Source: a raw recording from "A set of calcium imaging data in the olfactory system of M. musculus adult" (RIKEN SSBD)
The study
Two-photon GCaMP calcium imaging in living adult mice at several levels of the olfactory system (sensory neuron cell bodies, their axon terminals in olfactory bulb glomeruli, mitral/tufted cells), comparing activity during nasal airflow and during odors.

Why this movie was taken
It is one of a series of repeated trials on the same field (posterior2) at airflow rates of 50, 100 and 300 (probably mL/min); this is rate 50, trial 4. GCaMP (variant not recorded) is in olfactory sensory neuron axon terminals in glomeruli. Both panels show the same 509 x 509 µm field, 1.99 µm per pixel. Left: fluorescence in gray, lightly smoothed. Right: dF/F against the mean of 0-9 s, 4 µm blur: black no change, red to yellow to white increase (+12, +32, +60% or more), blue to cyan decrease (-10, -20%). There are 104 frames, 0.429 s apart, as a 3-frame running mean, from 0.0 to 44.2 s. Airflow times are not recorded; onset near 13 s is only inferred from sampled trials of the series, and the end is unknown. There is no motion or bleaching correction. Single sniffs cannot be resolved, and fast flicker or banding may be aliasing. The trial was not chosen for its content and may be uneventful.

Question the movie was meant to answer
Does fluorescence in the glomeruli change during nasal airflow at this rate, and if so where and when?

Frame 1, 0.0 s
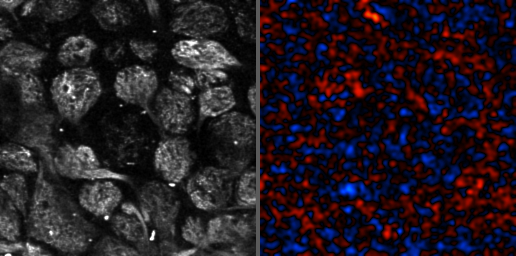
Olfactory sensory neurons send their axons from the nasal epithelium to the olfactory bulb, where those expressing the same odorant receptor converge on glomeruli. Each rounded, textured island here, mostly some 60-100 µm across, is probably one glomerulus packed with GCaMP-filled axon terminals, and the smooth streaks tapering into some of them are probably incoming axon bundles. The dark surrounds fit unlabelled juxtaglomerular cells and vessels. Resting brightness differs between glomeruli, which may reflect GCaMP level, axon density, depth or resting calcium, so it does not rank their activity.

When spikes reach the terminals, calcium enters and drives glutamate release onto mitral, tufted and periglomerular cells; GCaMP reports that calcium. In other rodent preparations airflow alone excites sensory axons in about half of the glomeruli, to different degrees, consistent with receptor-dependent mechanosensitivity (PMC13116878). Presynaptic GABA-B receptors, tonically activated by local periglomerular cells, limit calcium channels and release in these terminals (PMC13223235). The trial tests whether the low flow rate is enough.

The terminals now appear to be at rest, before the inferred onset. The dF/F map is a fine mottle of small rises and falls that mostly ignores glomerular borders. The few stronger patches, including a local dip in the lower part of the field, could be noise or slight spontaneous fluctuation; whether the mouse breathes through its nose is not recorded.

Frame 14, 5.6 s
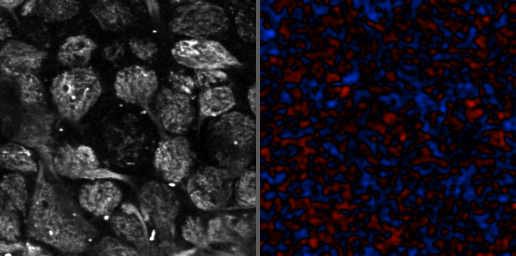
The axon terminals stay near resting calcium through these pre-onset seconds. No glomerulus rises as a unit and holds its level, and the gray image keeps the same glomeruli and bundles at about the same brightness.

The early local dip lay over part of a round glomerulus in the lower field. It faded within about a second, a weak rise appeared in the same area near 3.9 s, and that was gone by 5.6 s. A small patch near the upper edge lasted roughly two seconds before fading. Either could be a weak spontaneous or breathing-linked fluctuation, but noise or slight tissue movement explains them as well. The faint decrease near 1.7 s ran across glomerular borders, so it probably was not receptor-specific input, which would follow single glomeruli.

If air moves through the nose with each breath at this stage, it produces no clear, lasting calcium change here, although single-sniff signals would be blurred out. Because these seconds help define the baseline, the map says little about absolute resting activity.

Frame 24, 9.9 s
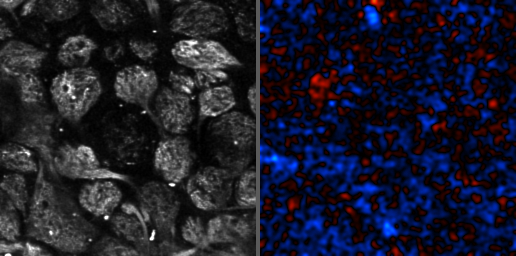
The axon terminals still show no clear glomerular activation before the inferred airflow onset, but the field is less even than before. From about 8.6 s a weak rise holds in one part of the large round glomerulus with a dark hole, on the side around that hole, and it is still there at 9.9 s. Shared receptor input should recruit most of a glomerulus's terminals, so this partial rise may be a local spontaneous fluctuation or a slight tissue shift at a sharp edge.

A faint decrease also spreads over the lower half by 9.9 s, strongest near a glomerulus at the field's lateral edge. It crosses glomeruli and the spaces between them, which argues against receptor-specific silencing. A small focal-depth shift or changing blood absorption is more likely, though diffuse presynaptic inhibition cannot be excluded. Adjacent rise and fall at an upper glomerulus, growing since about 6.9 s, also favors slight movement.

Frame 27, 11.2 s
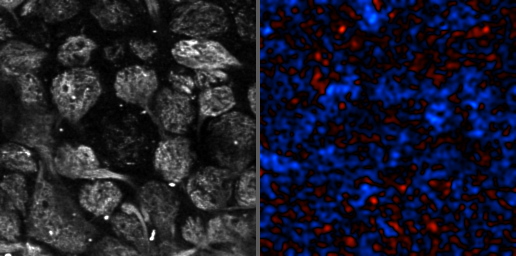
The axon terminals still show no calcium rise filling a glomerulus, so there is no clear sensory activation before the inferred onset. In the large glomerulus with the dark hole, the partial rise shrinks to a small remnant, and by 10.7 s a weak decrease lies beside it in the same glomerulus. That pairing favors a slight tissue or focus shift over spontaneous firing, as at the upper glomerulus, where the adjacent rise and fall persist.

The diffuse decrease is now more evident across the middle of the field, while the lowest part returns to a mixed pattern. A shifting band that ignores glomerular borders fits movement, blood absorption or aliased breathing better than presynaptic inhibition.

A more local decrease grows over part of the dim round glomerulus below the upper cluster and holds from about 10.3 to 11.2 s. Lower resting calcium in those terminals is possible, but it covers only part of the glomerulus and movement remains a likely explanation.

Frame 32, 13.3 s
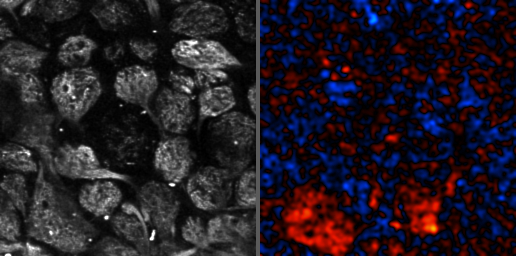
Sensory axon terminals in two glomeruli now take up calcium, the first clear activation in this trial. Between 12.9 and 13.3 s, GCaMP rises across much of the large triangular glomerulus in the lower field and the dim oval one beyond the bright round glomerulus. The round glomerulus between them shows no unified rise. Both rises roughly follow glomerular outlines without a visible tissue shift, so shared receptor input fits far better than movement or blood absorption.

The timing matches the inferred airflow onset, so even this low rate probably excites these inputs, either mechanically or through trace odor in the air. Spontaneous or sniff-driven firing remains possible. Running averaging blurs the onset and may understate the first rise.

Most other glomeruli stay at baseline, suggesting selective recruitment. Both responders are dim at rest, which favors a larger dF/F, but other dim glomeruli do not respond. The diffuse decrease had weakened by about 12.4 s, before this rise.

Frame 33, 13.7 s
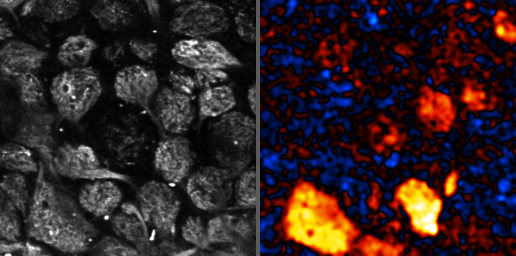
Calcium entry into the axon terminals of both first responders has strengthened sharply within one frame, and more glomeruli have joined. The triangular and oval glomeruli now rise almost throughout and end at their own borders. The oval one is strongest, reaching about 60% near its lower tip, and it brightens slightly in the gray image too. Such uniform, sharply bounded rises are expected when axons sharing one receptor fire together, and they argue further against movement.

Weaker rises appear in the dim round glomerulus below the upper cluster, part of a small neighbor, the very dim central glomerulus, one at the upper lateral edge, a narrow sliver beside the oval responder, and tissue along the lower edge. Recruitment is therefore broader than the two glomeruli at 13.3 s suggested. The newcomers may have higher thresholds or slower inputs, or began together but crossed the noise later.

Several bright glomeruli, including the round one between the main responders, remain near baseline, so input is still selective. Airflow is the probable drive.

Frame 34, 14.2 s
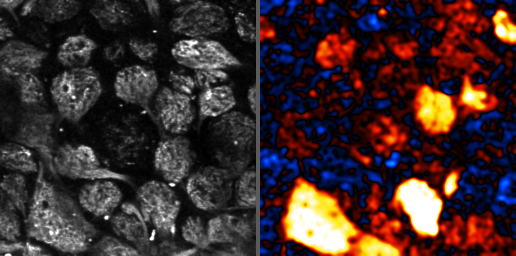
Calcium is still building in the sensory axon terminals, and the later responders are now catching up. The oval glomerulus is at or above the 60% display limit nearly throughout and much of the triangular one nears that limit. The unclipped gray image shows both still climbing, with the oval's proportional rise already about twice the triangular's. The dim round glomerulus below the upper cluster jumps from a patchy, weak rise to roughly a third above rest across nearly its whole area, and its small neighbor, the upper lateral-edge glomerulus and the lower-edge tissue also strengthen. This supports a common drive recruiting glomeruli with different sensitivities or delays, although running averaging can stretch an abrupt onset.

Weak rises now also follow the largest round glomerulus of the upper row and a dim one nearby. The central glomerulus rises a little further but stays patchy. The large glomerulus with the dark hole and the round one between the main responders still lack a clear unified rise, so presynaptic calcium entry remains selective even as recruitment broadens.

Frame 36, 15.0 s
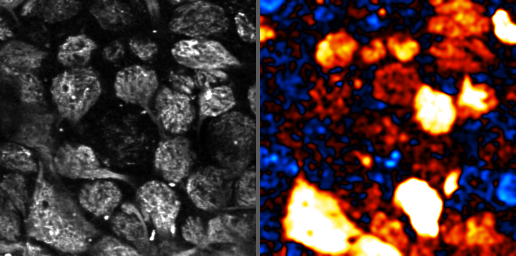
Airflow-timed calcium entry is now spreading to more sensory axon terminals while the first responders crest. In the unclipped gray image the triangular glomerulus slips slightly from its 14.6 s level, whereas the oval is still at its highest so far. The upper lateral-edge glomerulus has grown into one of the strongest responders, at or beyond the display limit, and the dim round glomerulus below the upper cluster and much of the lower-edge tissue reach it too. The three small glomeruli of the upper row climb steadily, and a weak rise outlines the rounded glomerulus beneath them.

The very bright elongated glomerulus and the one above it also join, so a dim resting signal is not required. Their rise is striped, probably from fast breathing-linked changes or movement sampled line by line. Graded, staggered recruitment fits receptor-specific sensitivities under a common drive, although GCaMP kinetics and averaging also slow the apparent rise.

The central glomerulus has already lost about half of its small rise. The dark-hole glomerulus remains patchy, and the round one between the main responders shows only a few percent. Opposite in sign, calcium signal in the lateral-edge glomerulus has been falling since the onset, by about a sixth so far, so airflow may be reducing resting input or release-linked calcium there.

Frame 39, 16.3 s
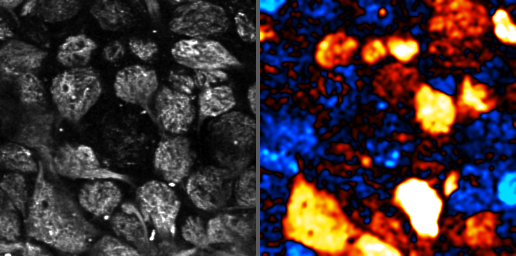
Calcium is already falling in most early-responding sensory axon terminals while part of the upper row still climbs, so the glomeruli separate in time course. Since 15.0 s the triangular glomerulus has lost nearly half of its rise, and the dim round one below the upper cluster, the lower-edge tissue and the upper lateral-edge one about 30%. The oval responder stays beyond the display limit, but the unclipped gray image shows it down by about a sixth. In the upper row the largest glomerulus weakens while the brightest small one nearly doubles. Receptor adaptation or presynaptic inhibition could cause the early fall; weakening airflow would have to spare the upper row.

The elongated glomerulus loses most of its striped rise, whereas the one above keeps a more even rise, making it the more convincing responder.

A second group now drops below rest: the hazy patch above the triangular glomerulus, the small edge glomerulus beside it, the lateral-edge glomerulus (down about a third) and, weakly, its large round neighbor. The deepest dips stop at sharp borders, other glomeruli stay near baseline, and the same terminals dim in other trials of this field, so lowered calcium fits better than blood absorption or focus drift. Inverse agonism lowering a receptor's basal activity (PMC7873010) or presynaptic inhibition could do this.

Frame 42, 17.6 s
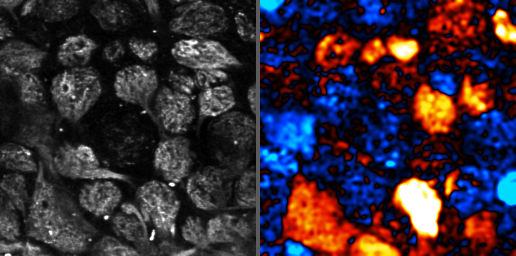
Calcium is now falling in most of the responding sensory axon terminals, but at different rates. Since 16.3 s the triangular glomerulus has lost about half of its remaining rise, and so has the upper lateral-edge one. The dim round glomerulus below the upper cluster, its small neighbor and the lower-edge tissue lose somewhat over a third. The oval responder slips below the display limit only along its margins, yet the unclipped gray image puts it about 40% below its peak. In the upper row the largest glomerulus turns patchy, while the brightest small one barely changes.

Unequal fading fits receptor adaptation or presynaptic inhibition differing between glomeruli. Airflow could also have ended, but in a trial of this field at rate 300 several of the same glomeruli stay well raised for seconds longer, so the end of flow is a less likely cause here.

The suppressed group deepens: the hazy patch above the triangular glomerulus is down by about a quarter, the lateral-edge glomerulus by about 40%, and the central glomerulus has swung from a rise to below rest. The bright column and elongated glomeruli remain near baseline, so no optical loss common to the field can explain either these dips or the responders' fall. The weak rise beneath the upper row has nearly gone.

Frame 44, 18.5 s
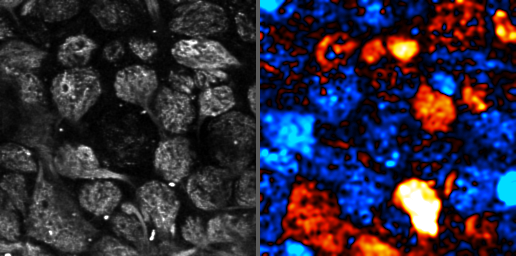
Calcium keeps falling in the responding sensory axon terminals, and the decline now reaches the upper row. The triangular glomerulus drops to a weak, patchy rise, most reduced in its upper part on the side facing the round glomerulus. The dim round glomerulus below the upper cluster, its small neighbor and the lower-edge tissue also weaken clearly. In the upper row, the brightest small glomerulus, nearly steady before, loses about a fifth of its rise, and the largest keeps only a crescent. The oval responder recedes at its margins on the map, and the unclipped gray image shows that it has fallen to about half of its peak. Such a shared decline with different rates fits adaptation or presynaptic inhibition during continuing flow, with calcium clearance setting how fast each signal can follow.

Non-responders now dip further: the decrease fills more of the dark-hole glomerulus and the round one between the main responders, each down about 10%. These shallower dips follow glomerular outlines and come some two seconds after the onset, after a slight rise, later than in the lateral-edge glomerulus, which fell from the start. The delay would suit presynaptic inhibition recruited by the activated glomeruli, although slower loss of resting input remains possible.

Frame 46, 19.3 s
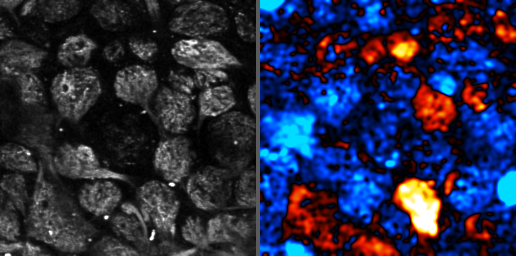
Calcium keeps falling in the sensory axon terminals, and the strongest responder now shows its decline openly. The oval glomerulus drops below the display limit over most of its upper half, leaving its core and lower tip highest, and stands at roughly 40% of its peak. It still far outlasts the triangular glomerulus, down to about a tenth, which suggests stronger or longer-lasting input, or slower adaptation.

The triangular glomerulus fades unevenly: terminals facing the round glomerulus approach baseline, while a strip along the opposite side holds a clearer rise. Terminals sharing one receptor should decline together, so this area may contain more than one glomerulus, or a small focus change may be subtracting unequally.

The brightest small upper-row glomerulus and the lower-edge tissue dim steadily, and the largest upper-row glomerulus keeps only fragments of its crescent. The suppressed group nears its floor: the lateral-edge glomerulus and the hazy patch are about 40% below rest, the dark-hole and round ones about 15%. The elongated glomerulus dips by only some 7%. An optical loss shared by the field can therefore be no more than a few percent, and the larger, glomerulus-bound dips probably report less resting calcium, from reduced input or presynaptic inhibition.

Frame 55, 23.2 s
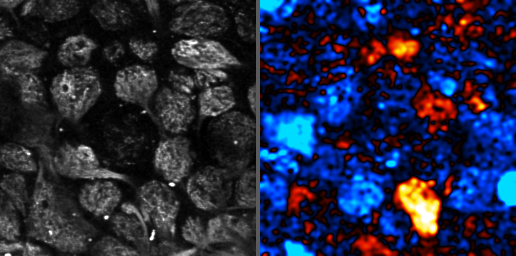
Calcium keeps draining from the sensory axon terminals, but much more slowly than during 16-19 s. The triangular glomerulus is back near baseline except for a patch in its upper corner, away from the round glomerulus. The largest upper-row glomerulus and the upper lateral-edge one are almost lost in noise. The dim round glomerulus and lower-edge tissue fade gradually, and the brightest small upper-row glomerulus loses about a quarter of its remaining rise. The oval one remains strongest, easing only from about 40% to 30% of its peak, and on the map falls below the display limit except near its lower tip. Such a shoulder suggests persisting weak drive onto adapted inputs rather than simple clearance.

The suppressed terminals hold their low level over the same seconds. The lateral-edge glomerulus and the hazy patch stay about 40% below rest, the round glomerulus between the main responders sinks slightly to about 18%, and only the dark-hole one eases.

A dip that lasts as long as the residual excitation, and that recurs in the same glomeruli in other trials of this field, points to sustained suppression of resting input or of terminal calcium. Blood absorption or focus drift would not choose the same glomerular outlines each time.

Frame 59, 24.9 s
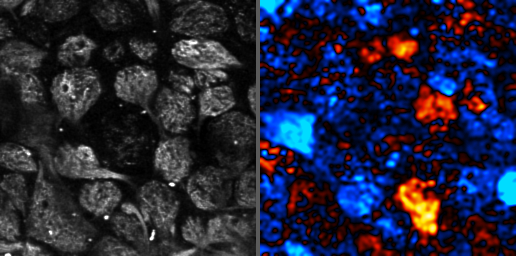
The sensory axon terminals change course together near 24 s, as if their common drive has just been removed. The oval responder, which had been easing slowly, now drops two to three times faster and falls below the display limit even at its lower tip. Within the same second the suppressed terminals start back toward rest in the lateral-edge glomerulus, the hazy patch and the round glomerulus between the main responders. The same break comes at about 24 s in other trials of this field, including one at rate 300, so airflow probably ended here, though its timing is not recorded.

The small edge glomerulus above the triangular one, suppressed by about a fifth until now, switches from a decrease to a patchy rise, mostly after 24.0 s. It also climbs at this moment in the other trials at this rate, and the tissue barely shifts, so late terminal firing is far more likely than movement. Release from suppression or a response to the end of flow could drive it.

The dim round glomerulus below the upper cluster strengthens modestly and evenly, reversing its fade, while the brightest small upper-row glomerulus holds, so easing inhibition may be raising calcium in some former responders as well.

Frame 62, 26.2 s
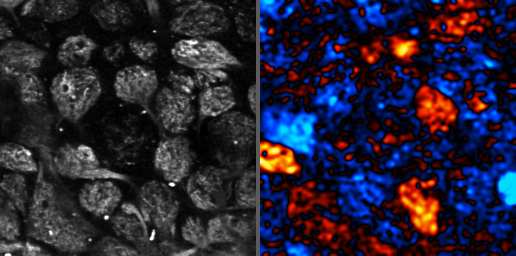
The sensory axon terminals of the small edge glomerulus above the triangular one now take up calcium as a unit. Their rise is steepest between about 24.5 and 25.3 s, then slows, and by 26.2 s it fills most of the glomerulus, reaching roughly 50% in places, with brightening in the gray image. It follows the border without a visible shift, so it is firing or released terminal calcium rather than movement.

This glomerulus was suppressed while others responded, and its uptake begins as the oval responder's decline steepens. A rebound after suppression or a response to the probable end of flow therefore fits better than a slow, delayed onset input. Which of the two applies cannot be separated here.

The oval responder has lost another third of its remaining rise since 24.9 s. Weaker rises return in parts of the triangular glomerulus and strengthen in the one above the elongated glomerulus, while the dim round one holds. The lateral-edge glomerulus, the hazy patch and the round glomerulus keep recovering, which suggests that suppression is lifting across several glomeruli at once, with different inputs emerging from it to different degrees.

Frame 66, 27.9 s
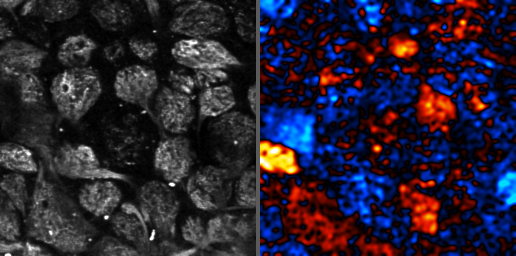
Calcium is moving in opposite directions in different sensory axon terminals, so no single drive or optical drift explains this phase. The small edge glomerulus above the triangular one keeps rising, gradually filling in until several parts near the display limit. Over the same seconds the oval responder falls to about half of its 26.2 s rise, now strongest at its lower tip, as expected if its drive has stopped and calcium is clearing. The dim round glomerulus below the upper cluster hardly changes, and the brightest small upper-row one fades.

The triangular glomerulus regains a weak rise that spreads from scattered parts through much of its area. The same small second uptake follows the break at 24 s in the other trials at this rate, so it probably reflects renewed terminal calcium, from weak continuing input or easing presynaptic inhibition.

The lateral-edge glomerulus is recovering steadily: its decrease breaks up on the map from about 27.0 s, but the unclipped gray image shows it lifting since about 24.5 s. The hazy patch recovers too, while the round glomerulus between the main responders stays low. The very dim central glomerulus shows scattered weak rises, too patchy to count as a response.

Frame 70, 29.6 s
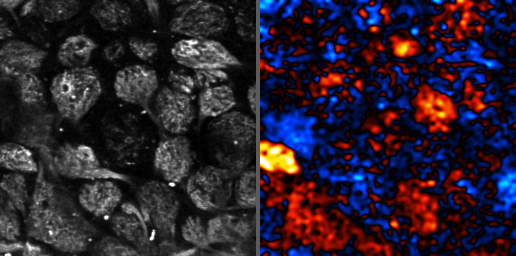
Calcium in the sensory axon terminals of the small edge glomerulus stops climbing clearly and holds high, with parts near or at the display limit. Its late response is thus sustained for seconds, as steady input or slow calcium clearance would produce, rather than being a brief burst.

The triangular glomerulus gains slowly and more evenly, its weak rise now filling most of its area, and the dim round one below the upper cluster strengthens slightly. Meanwhile the oval responder keeps falling to a weak, patchy rise, its lower tip no longer standing out. First responders are therefore following different courses, perhaps because adaptation, presynaptic inhibition or renewed input differs between them.

The round glomerulus between the main responders, the hazy patch and the lateral-edge glomerulus all ease further toward baseline. Their recovery began as the oval's decline steepened, and it returns each to about its own resting level, as expected when suppression of resting input or of terminal calcium lifts. The bright elongated glomerulus changes by only a few percent, so a fading optical loss cannot supply most of this recovery. The central glomerulus stays patchy.

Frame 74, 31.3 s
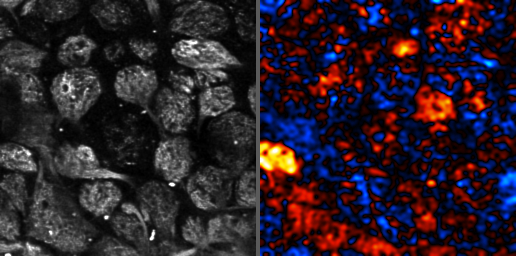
The sensory axon terminals of the oval glomerulus, the strongest early responder, have now nearly returned to baseline calcium. Their weak rise breaks into fragments, mostly toward the lower tip. Since about 24 s the oval's signal has halved roughly every two seconds. The small edge glomerulus, by contrast, has stayed within about a tenth of its peak near 30 s, so continuing input, or much slower clearance there, must be maintaining it.

The triangular glomerulus stops gaining. Its weak rise thins slightly and becomes banded across the scan lines by 30.9 s, so fast breathing-linked signals or slight movement may contribute. The lower-edge tissue beside it regains a modest rise, so renewed drive there remains possible.

The dim round glomerulus below the upper cluster and the brightest small upper-row one hold roughly steady, despite further recovery in the hazy patch and the lateral-edge glomerulus. Those two are now only about a tenth below rest, and the round glomerulus between the main responders is back near baseline. Recovery in the suppressed terminals therefore no longer brings a general rise in the responders, which argues for local release from suppression rather than a change in optics.

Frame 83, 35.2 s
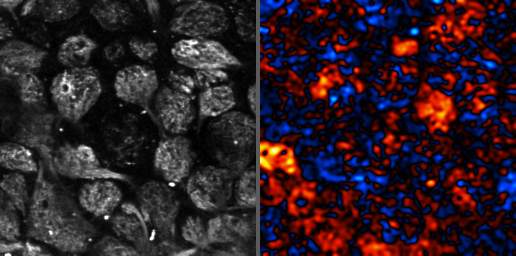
The sensory axon terminals of the small edge glomerulus are now clearing calcium. Since 31.3 s their rise has fallen by about 40%, slipping from the display limit in most parts but still filling the glomerulus, while the hazy patch beside it returns almost to rest. Returning optical loss there is therefore an unlikely cause, and fading input, adaptation or presynaptic inhibition fits better.

The dim round glomerulus below the upper cluster holds a moderate rise that becomes slightly fuller around 34 s, so its renewed input or slow clearance continues. The oval responder's remnants are nearly gone. The triangular glomerulus keeps its weak rise until about 34.3 s, then thins. The brightest small upper-row glomerulus loses about a quarter of its remaining rise.

Not every local change looks like firing. A decrease deepens in part of the glomerulus below the hazy patch and along its tapering axon bundle, while by 35.2 s a partial rise appears beside a decrease in the dark-hole glomerulus. As before the airflow, that pairing favors slight tissue or focus movement, and the whole field now sits about 0.4 µm from its starting position, enough to matter at such bright, sharp edges.

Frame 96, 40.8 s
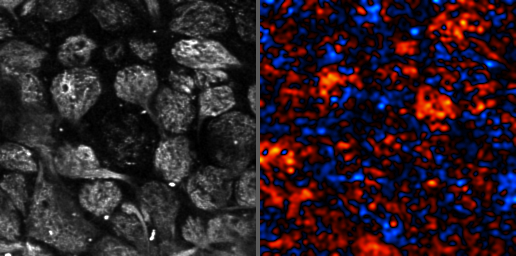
The sensory axon terminals of the small edge glomerulus keep clearing calcium, losing about half of the rise they held at 35.2 s. What is left is a moderate, patchier signal, so the late response drains over several seconds, more slowly than the oval responder's did. Fading input with slow clearance fits, though adaptation or presynaptic inhibition could contribute.

The dim round glomerulus below the upper cluster slips a little but keeps a moderate rise, and the glomerulus above the elongated one becomes slightly fuller around 37-38 s and then holds. Their persistence argues against a field-wide optical loss as the cause of the edge glomerulus's fall, and suggests weak continuing input or a shifted baseline. The triangular glomerulus loses most of its weak rise except in its upper part, and the brightest small upper-row glomerulus drops to a faint rise.

The partial rise beside a decrease in the dark-hole glomerulus and the dimming along the axon bundle both persist, which favors a lasting small displacement or focus change over firing.

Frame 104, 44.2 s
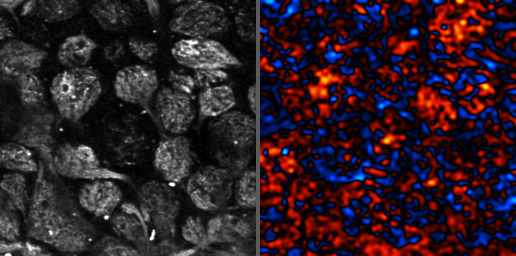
The sensory axon terminals of the small edge glomerulus keep clearing calcium, falling gradually to a weak, patchy rise by the end, so the late response is largely over. The triangular glomerulus loses the clearer rise in its upper part, leaving a faint mottle that barely differs from its surroundings. The dim round glomerulus below the upper cluster thins slightly after about 43 s, while its small neighbor regains a patchy rise. The glomerulus above the elongated one still holds; weak continuing input could sustain it, but so could a shifted baseline.

The dimming along the axon bundle now runs beside a parallel strip of increase, which favors a small lasting displacement over lower calcium.

Overall, selective glomeruli took up calcium at the inferred onset even at this low rate, others fell below rest, and one suppressed glomerulus rose as the responders' decline steepened near 24 s. Airflow probably drove the first two groups and its end probably released the third, since all of this recurs at the same times in other trials at this rate, but the flow itself was not recorded.

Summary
Olfactory sensory neurons sharing a receptor send axons to common glomeruli. Spikes there open calcium channels, driving transmitter release, and GCaMP reports that calcium. From 0 to about 12.5 s, no glomerulus rose as a unit; weak rises and dips mostly ignored glomerular borders. Between 12.9 and 13.3 s, terminals in the triangular and oval glomeruli took up calcium, then rose sharply by 13.7 s. More glomeruli joined through about 15 s, including the dim round one, the upper lateral-edge one and the upper row, while others stayed near baseline. The earliest responders peaked at 14.6-15.4 s and fell at unequal rates: by 18.5 s the triangular glomerulus was weak, whereas the oval kept half its peak. Other terminals fell below rest, by about 40% in the lateral-edge glomerulus and the hazy patch, held their lowest levels from about 19 to 24 s, then recovered. Near 24 s the oval began to fall two to three times faster, fading by about 31 s, and a small edge glomerulus, suppressed until then, rose, held near 28-31 s and drained by 44.2 s. Adaptation, presynaptic inhibition, reduced resting input and slow clearance could shape these courses.

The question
The movie answers it largely. Fluorescence clearly changes in selected glomeruli: frames from 13.3 to 15.0 s show rises that fill individual glomeruli and stop at their borders, which movement or blood absorption would hardly produce. The oval, triangular, dim round and upper lateral-edge glomeruli, the upper row and the lower-edge tissue respond most clearly; the frame at 18.5 s shows their unequal decline beside sharply bounded decreases. The start matches the inferred onset near 13 s, and the same glomeruli rise, dip and rebound at the same times in the three other trials at this rate, so airflow is the probable drive. The shared break near 24 s, also seen at rates 100 and 300, probably marks its end. Without a flow record neither time is proven, nor can mechanical force be separated from trace odor or altered breathing.

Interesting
First, the small edge glomerulus was suppressed by about a fifth, then rose from about 24 s. It does this in every trial at rate 50 and in the one checked at 100. In the one checked at 300 it dips as deeply but only returns to rest, so release from suppression alone may not explain the overshoot. It could be an off response or a rebound. Logging flow and varying its duration would show whether the rise follows the end of flow.

Second, suppression is as selective as excitation. The dips follow glomerular outlines and recur between trials, while neighboring bright glomeruli change by only about 5%, which makes blood absorption or focus drift unlikely as the main cause. Inverse agonism at receptors (PMC7873010) or GABA-B inhibition of terminals (PMC13223235) could lower resting calcium; the lateral-edge glomerulus fell at once, the round and dark-hole ones some two seconds later, so both may act. Imaging the cell bodies in the nose and blocking GABA-B in the bulb would separate them.

Third, the triangular glomerulus fell within seconds and later partly recovered, while the oval outlasted it, in all four trials at this rate. Receptor-specific adaptation or differing inhibition could explain this. Comparing the cell bodies of the same receptor types would separate adaptation in the nose from control in the bulb.

